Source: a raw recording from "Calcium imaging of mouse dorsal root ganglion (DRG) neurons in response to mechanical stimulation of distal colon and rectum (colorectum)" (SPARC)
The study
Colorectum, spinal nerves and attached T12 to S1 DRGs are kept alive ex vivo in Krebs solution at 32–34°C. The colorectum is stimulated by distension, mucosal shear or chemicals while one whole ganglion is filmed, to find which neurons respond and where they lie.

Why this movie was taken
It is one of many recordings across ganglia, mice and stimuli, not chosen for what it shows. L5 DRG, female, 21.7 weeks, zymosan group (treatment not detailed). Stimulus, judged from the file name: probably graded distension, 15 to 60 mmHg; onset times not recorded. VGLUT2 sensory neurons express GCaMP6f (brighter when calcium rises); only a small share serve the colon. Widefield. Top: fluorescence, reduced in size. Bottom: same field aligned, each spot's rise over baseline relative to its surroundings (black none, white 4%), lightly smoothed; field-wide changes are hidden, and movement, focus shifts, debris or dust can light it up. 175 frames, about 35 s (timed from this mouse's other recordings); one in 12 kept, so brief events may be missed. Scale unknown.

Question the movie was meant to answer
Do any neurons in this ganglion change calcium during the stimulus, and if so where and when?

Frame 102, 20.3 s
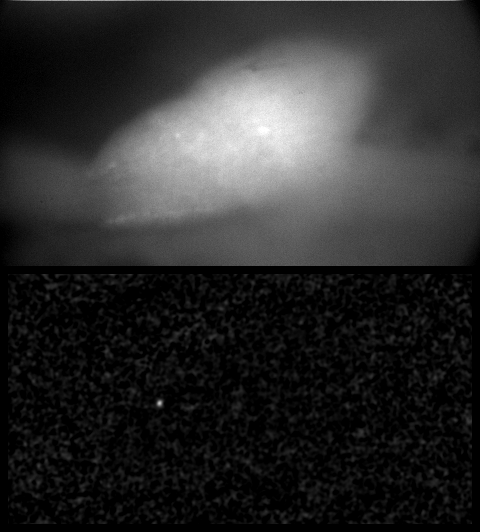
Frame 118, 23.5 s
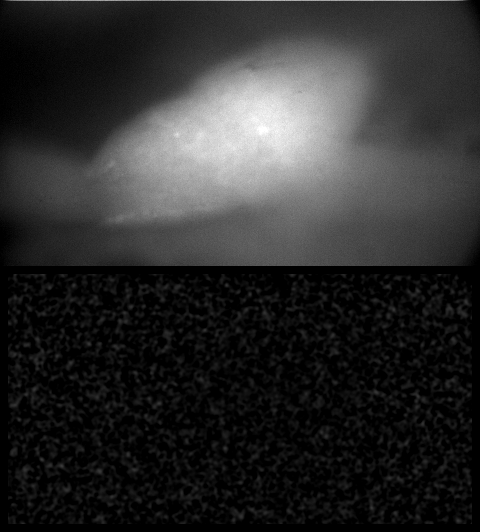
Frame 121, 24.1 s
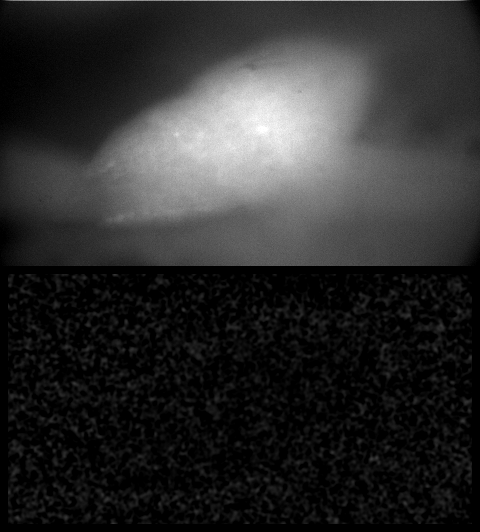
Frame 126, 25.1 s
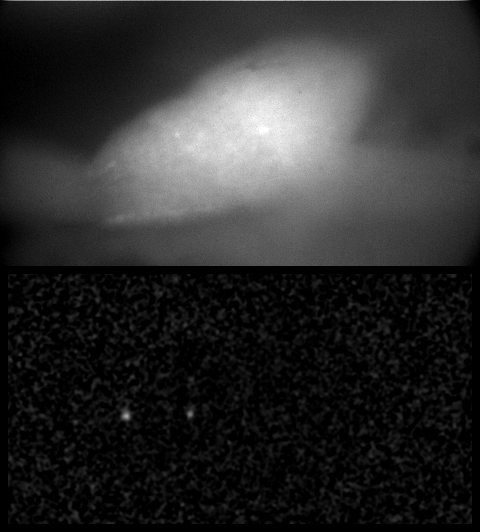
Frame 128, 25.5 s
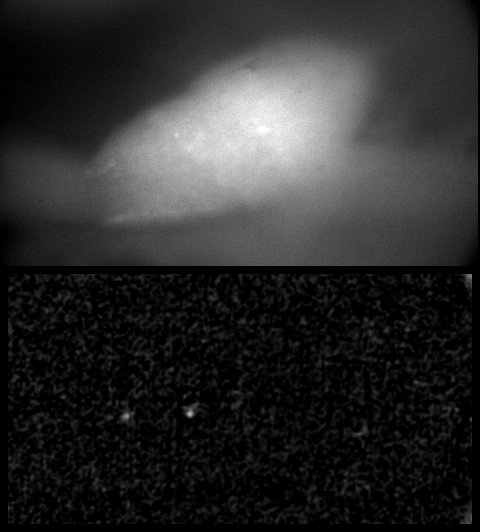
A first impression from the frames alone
Two separated neurons start firing together just before the fourth probable distension step. Seen: neither soma stands out at 24.1 s, and both are clear at 24.9 s. The notes place both onsets at about 24.7 s, while the field was still bright and the tissue still, so movement is a poor explanation. After the shared start, one falls while the other rises. Inference: the shared onset suggests a common trigger. Candidates are early pressure build-up before the light marker, a contraction of the colon wall, or cross-excitation through satellite glia. Established: coupling between neighbouring DRG neurons is reported to increase after inflammation, and this mouse is in the zymosan group, but these two cells are not adjacent. One shared onset can still be chance.

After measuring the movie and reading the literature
Two distant neurons brightened together before a stretch
Two sensory nerve cells roughly a quarter of a millimetre apart brightened almost together, about half a second before the fourth probable stretch of the gut, but this was a single event, one of the two cells had also fired alone earlier, and coincidence cannot be told apart from a shared trigger.

The test that would settle this, same-plane repeats with a pressure log, cannot be run on these files. What is seen is one event: one near-simultaneous onset of two cells in one movie, repeated in 0 of 3 other movies of this ganglion, only one of which is clearly the same plane.

The event itself is real. Strictly within the bright interval, B rises 2.37% and C 1.12% over their surrounds; none of 1432 control spots does as much, and A between them is silent. Unsmoothed fits put the two onsets within about 0.2-0.35 s of each other, with one of four fits borderline against a shared onset. The light marker falls every 32 frames, matching the paper's program-controlled 5-s steps. B leads the fourth fall securely; C's lead is favoured but can be as short as 0.25 frame. The ganglion is still until frame 126.

The biology argues for caution. B had already risen alone late in the first step, with C flat, so it was paired in 1 of 2 events. It answers none of the first three step onsets and dies away through what should be the strongest stretch. It looks like a sparse, irregular firer rather than a pressure-coding afferent (inference). Such firing exists in this preparation: neuron D gives one transient in each of three other recordings of this ganglion at unrelated times, and a cell in another mouse fires twice before its first marker drop. C's slow decline may be a longer burst or a step-4 response begun early; this sampling cannot tell.

Against chance, random timing produces such a pair only 5.5% of the time in this movie, or 11% over four, and the sum ignores both the nearby step and the after-the-fact choice. I put chance at about 55%. A gut contraction or pressure change is the main rival (25%): it needs no contact between cells and would not have to move the ganglion. Marker lag is possible, since A also starts slightly before its own fall. Glial cross-excitation is unlikely at about 250 µm with A silent, but untested.

Clustered firing of adjacent neurons is published after nerve injury, and increased glial coupling after colonic inflammation. The source passages read do not mention this pair; its figures were unavailable. What remains new is a single coincidence. The observation stands; the common trigger is untested.

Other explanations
1) Common trigger in the gut wall (contraction, leak or valve-sequence pressure) before the marker drop (about 25%). For: near-shared onset; pre-step timing; C keeps rising across the step; nifedipine is in the 2019 Krebs but not listed in 2021. Against: no shift or brightness change in 119-125, though a gut contraction need not move the ganglion; B fades in the strongest step; A starts 0.25-1.25 frames before its own drop, so a marker lag of up to about 1 frame is possible. Untested: no pressure log.
2) Both are step-4 responses with marker lag (about 12%). For: A's fit also falls slightly before its drop; C's lead can be as short as 0.25 frame. Against: B's lead is at least 1.25 frames; drops are 32 frames apart; B does not sustain.
3) Cross-excitation or glial coupling (about 5%). For: coupling rises in colitis models. Against: about 250 µm, A between them silent, B's first event did not recruit C. No blocker test.
4) Movement, focus, dust (about 3%). Against: a check controls, still tissue. The crescent beside C appears only after the shift at 126-127.

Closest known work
Nearest: PMC12140901 (opened, selected passages). Adjacent DRG neurons fire together sporadically after nerve injury, triggered by vessel movement; poking evoked clusters in 6 of 7 injured and 0 of 8 normal isolated DRGs, mean 10.5 cells. Same: sporadic co-firing in DRG. Differs: adjacent, many cells, nerve injury, repeated. Left as new: one pair of distant cells, once, which is not enough for a claim. PMC4602093 (opened, selected passages): colonic inflammation or obstruction raises satellite-glia coupling and excitability; dye coupling, not co-firing. PMC6513768 (opened, selected passages): same laboratory; L5 held 0.9% of the lumbosacral colorectal afferents, all seven high-threshold muscular; B does not behave like that class. PMC4549732 (abstract only): cross-excitation in sensory ganglia.

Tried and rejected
Unguided detectors: a check was swamped by dust at marker transitions; a check, restricted to stable intervals, found D and E but missed A, B and C in the main movie (its brightness mask and window rules exclude or weaken them), so it fails its positive control and gives no event rate. Its hits in the two other-mouse movies are mostly movement (negative excursions equally large); only the compact cell at (170,281) was checked by trace. Phase-correlation alignment flipped between dust and tissue, replaced by gradient fits. Simple lamp dimming: dimming is uneven, 0-7%. Projection or averaging: the lower panel smooths in time and could advance onsets, but all timings here use raw, unsmoothed frames. Keeping 1 frame in 12 cannot create the rises but limits simultaneity to about 0.2 s and hides single spikes. Size reduction could blend neighbouring cells into one spot.

